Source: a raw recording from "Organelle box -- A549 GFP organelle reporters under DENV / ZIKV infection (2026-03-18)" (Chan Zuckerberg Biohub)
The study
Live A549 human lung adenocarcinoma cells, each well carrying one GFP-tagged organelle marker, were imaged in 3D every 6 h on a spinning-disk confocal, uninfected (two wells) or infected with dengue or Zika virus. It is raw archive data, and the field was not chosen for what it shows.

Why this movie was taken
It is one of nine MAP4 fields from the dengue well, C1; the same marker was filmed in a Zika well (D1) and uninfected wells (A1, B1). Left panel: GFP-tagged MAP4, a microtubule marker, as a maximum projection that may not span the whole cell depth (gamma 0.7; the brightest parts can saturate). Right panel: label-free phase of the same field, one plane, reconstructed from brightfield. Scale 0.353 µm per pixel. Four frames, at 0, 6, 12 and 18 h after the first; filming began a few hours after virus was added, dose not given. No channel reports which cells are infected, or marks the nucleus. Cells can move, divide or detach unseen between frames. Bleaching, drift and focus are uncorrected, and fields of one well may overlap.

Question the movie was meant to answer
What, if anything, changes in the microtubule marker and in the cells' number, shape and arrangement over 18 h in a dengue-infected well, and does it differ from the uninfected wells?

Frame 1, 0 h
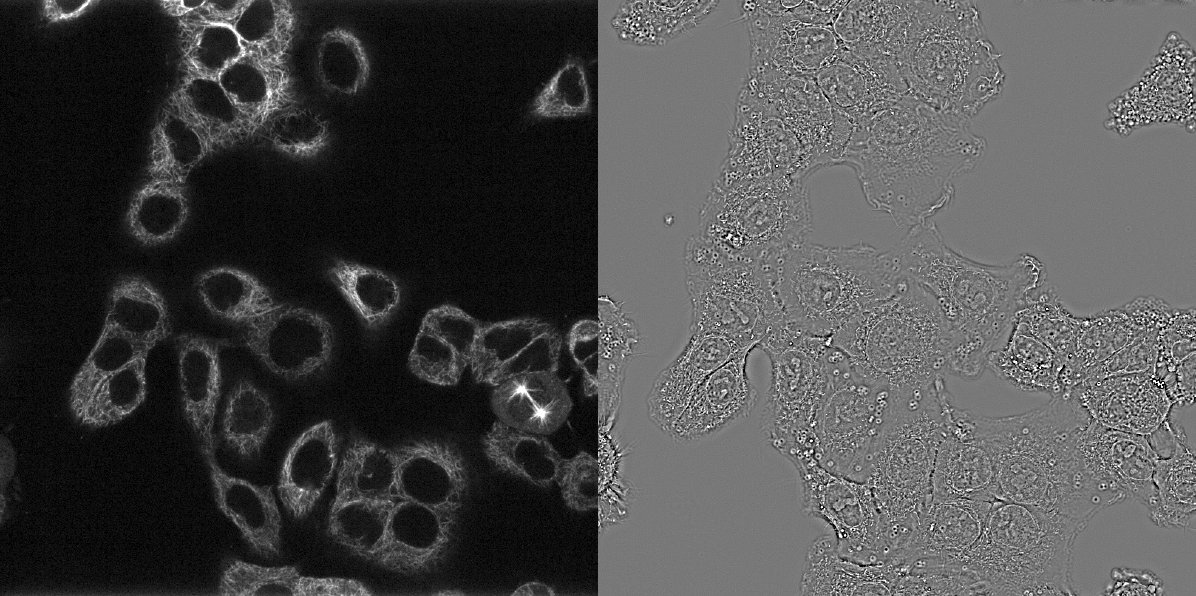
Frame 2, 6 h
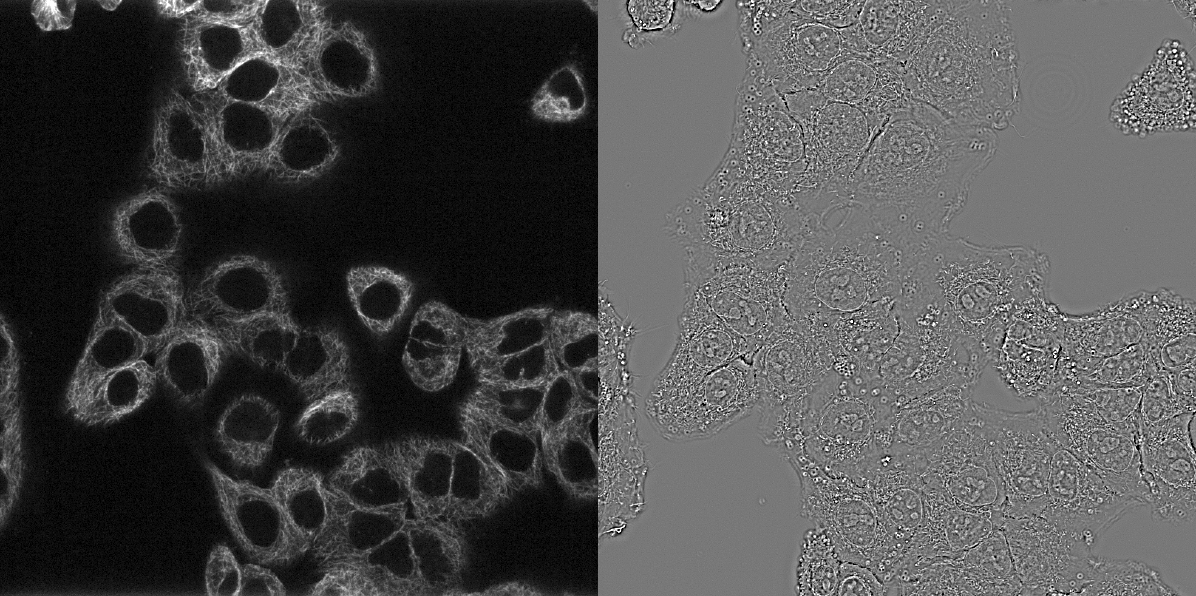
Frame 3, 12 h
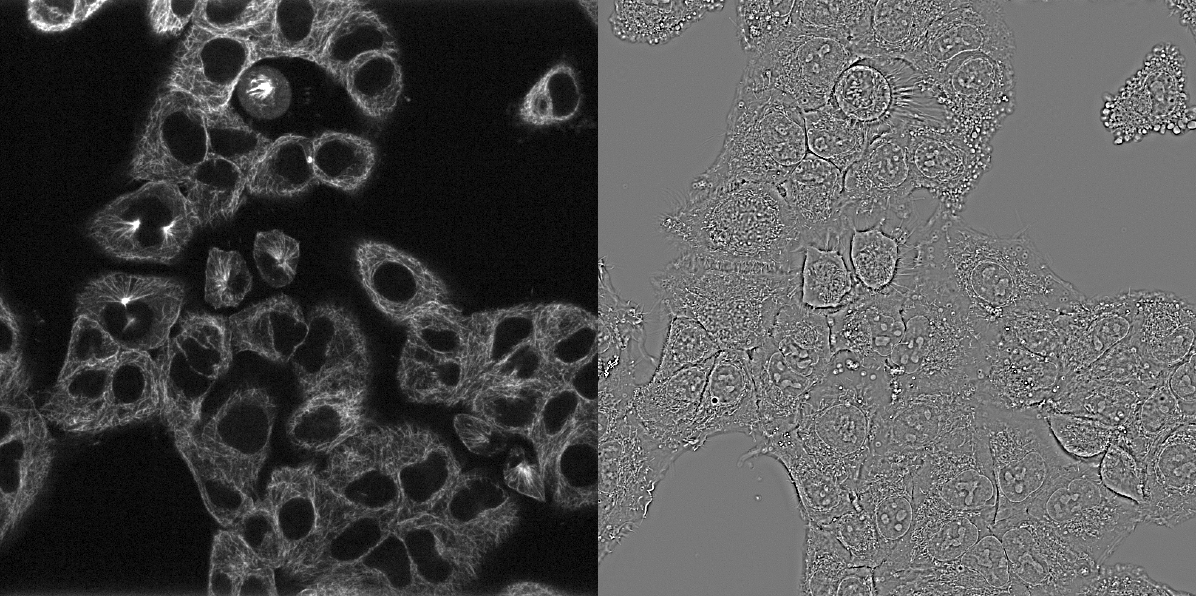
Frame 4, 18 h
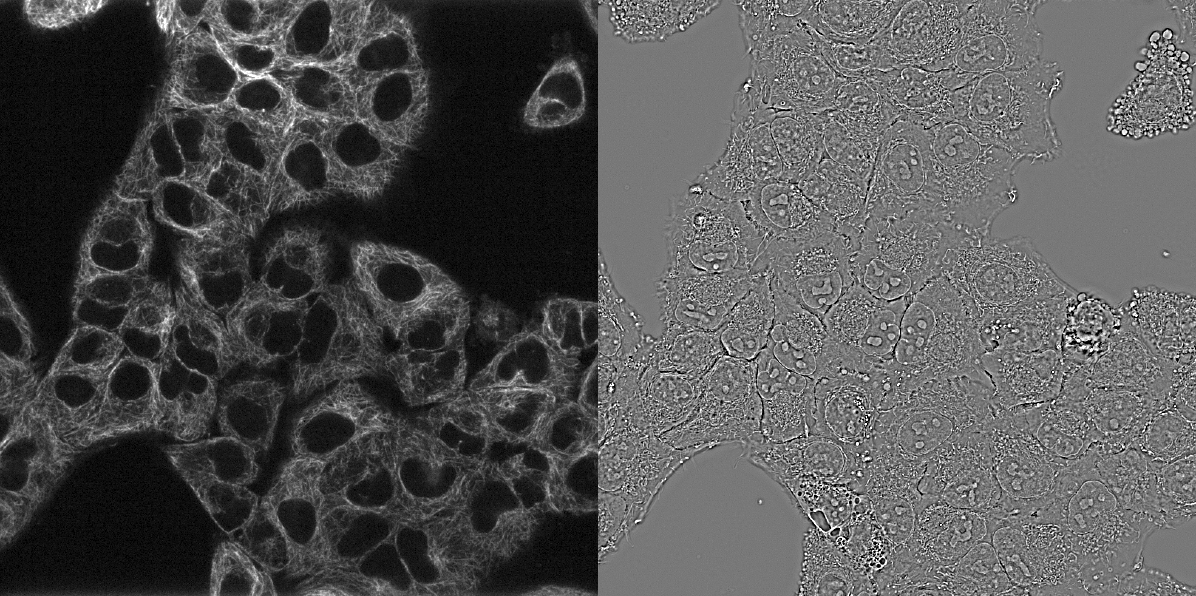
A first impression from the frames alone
A perinuclear MAP4 cap becomes a ring and then a larger zone in one isolated cell with no division seen. The cell has a bright MAP4 cap against its nucleus at 6 h, a small filament-rimmed ring at 12 h and a wider rimmed zone at 18 h. It touches no neighbours and stays in place, so crowding and recent division explain this zone poorly. It is the one place where growth of such a zone can be followed in a single traceable cell. It is also a stressed-looking cell, so a swelling vacuole, autophagic body or early death process is possible.

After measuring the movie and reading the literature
Microtubule-rimmed pocket beside nucleus in dengue-well cell
In one cell of a dengue-treated well, a bright microtubule clump beside the nucleus is followed by a small ring and then a larger rimmed pocket, resembling a compartment dengue-family viruses are known to build, though infection of this cell was not shown and the three structures may not be one.

Flaviviruses gather endoplasmic reticulum into a compartment beside the nucleus, and microtubules can form a cage round it. Does one granular cell in a dengue well show this growing? The decisive tests, an infection marker, a nuclear channel and the z-stack, are not available, so the cause cannot be told.

The sequence is there, in one cell. MAP4 is ordinary at 0 h, clumped in a nuclear notch at 6 h, a ring round a dark core at 12 h, and an arc-bounded poor zone at 18 h. The zone goes from 7 to 35 µm², four to nine fold depending on threshold, but merges with the nucleus at loose thresholds. Nuclear area does not fall. The centres are 7 and 4 µm apart, so one structure is plausible but inferred. The cell reaches the edge of the field, so it cannot be called free of neighbours. Nothing saturates, but a projection of part of the depth could alter the apparent size.

I then scored 103 holes from six fields with labels hidden. Strict rimmed zones beside a darker nucleus were 11 of 44 holes in three infected fields at 18 h and 0 of 10 in three uninfected fields. Ten of the eleven were in dengue. I had seen the 18 h tiles before and recognised the index cell. The infected fields are more crowded, and each condition is a well, so this is a lead about these fields and not a virus effect.

Several results go the other way. At 12 h the strict score was 1 of 32 against 0 of 17, and the lenient score 3 of 32 against 2 of 17. Crude hole ratios separate the conditions only at 18 h; at 6 h the uninfected fields were higher. An uninfected granular cell had a 9.5 µm² second hole at 12 h, larger than the index ring, and another uninfected pair held holes up to 36 µm². The index zone is smooth in phase and nearly as MAP4-poor as the nucleus, so a nuclear lobe is a serious rival.

A replication compartment remains the likeliest single reading, at about 45 per cent. It is a known structure: toroidal viroplasms with microtubule cages and concave nuclei in Zika, with dengue toroids mature only at 48 h (PMC8699624); one-sided clusters in A549 (PMC13288479); live growth in the ER (PMC10754076). The record reports no result and no paper was found. Only the MAP4 order of events in one live cell is left as possibly new.

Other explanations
1. Nuclear lobe, micronucleus or folded nucleus with a MAP4-lined groove, 0.25. For: MAP4 and phase texture close to the nucleus, one smooth patch spans both at 18 h, and zone and nucleus merge at loose thresholds. Against: nuclear area does not fall; the 12 h ring is outside the nucleus. 2. Vacuole, autophagic body or early death, 0.15. For: granular from 0 h, larger blebs at 18 h. Against: no sharp phase border as in the ZIKV_4 vacuoles. 3. Ordinary centrosome/Golgi pocket, or unrelated structures at different depths, 0.13. For: uninfected granular cells with notch, cap and holes of similar size; one of them shows a mitosis-like aster 6 h later. Against: no traced several-fold growth in one uninfected cell. 4. Projection, display or focus artefact, 0.02 for the structures themselves: no saturation, rim resolved over many pixels. But a projection that spans only part of the depth could change the apparent zone size between frames if focus shifts, so the growth figure is less safe than the presence of the zone.

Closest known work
Nearest: PMC8699624 (opened, passages read): SNB19 cells; Zika forms a toroidal viroplasm beside a concave nucleus with a microtubule cage round it and a microtubule cluster in its core; DENV-2 makes similar toroids, mature at 48 h. Same: position, rim. Differs: cell line, tubulin stain and EB3 instead of MAP4, infection marked, core filled, slower dengue timing. PMC13288479 (opened, passages): A549; WNV and ZIKV replication vesicles cluster on one side of the nucleus, vimentin cage, microtubule cage round cluster and nucleus; fixed cells, not dengue in the passages read. PMC10754076 (opened, passages): live ER clusters grow, merge and converge beside the nucleus, 50-300 µm², DENV too; movement independent of microtubules. The index zone, 35 µm², is below that size range. PMC9640912 (opened, passages): perinuclear ER signal rises over 20 h in live DENV-infected U2OS. Abstract only: PMC12968617 (vimentin cage, DENV and ZIKV), PMC10766649 (SUN2 and cytoskeleton). Left as new: only the MAP4 order of events in one live dengue-well A549 cell.

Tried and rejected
Fixed-threshold nuclear segmentation leaked in frames 2-3; a convex-hull mask replaced it. Phase texture does not discriminate: the zone is smooth, but so is the nucleus, and known vacuoles gave SD 33-58 because small discs caught their borders. The hole detector includes nuclei and gaps in every condition and, with its 12 µm² minimum, misses the 12 h index ring (7 µm²), so it cannot show that small rings are absent from controls; the label-hidden score replaces it for large zones only. The same hull-mask measure failed on one uninfected group (areas of 288-377 µm² that are gaps between cells) and is not used there.

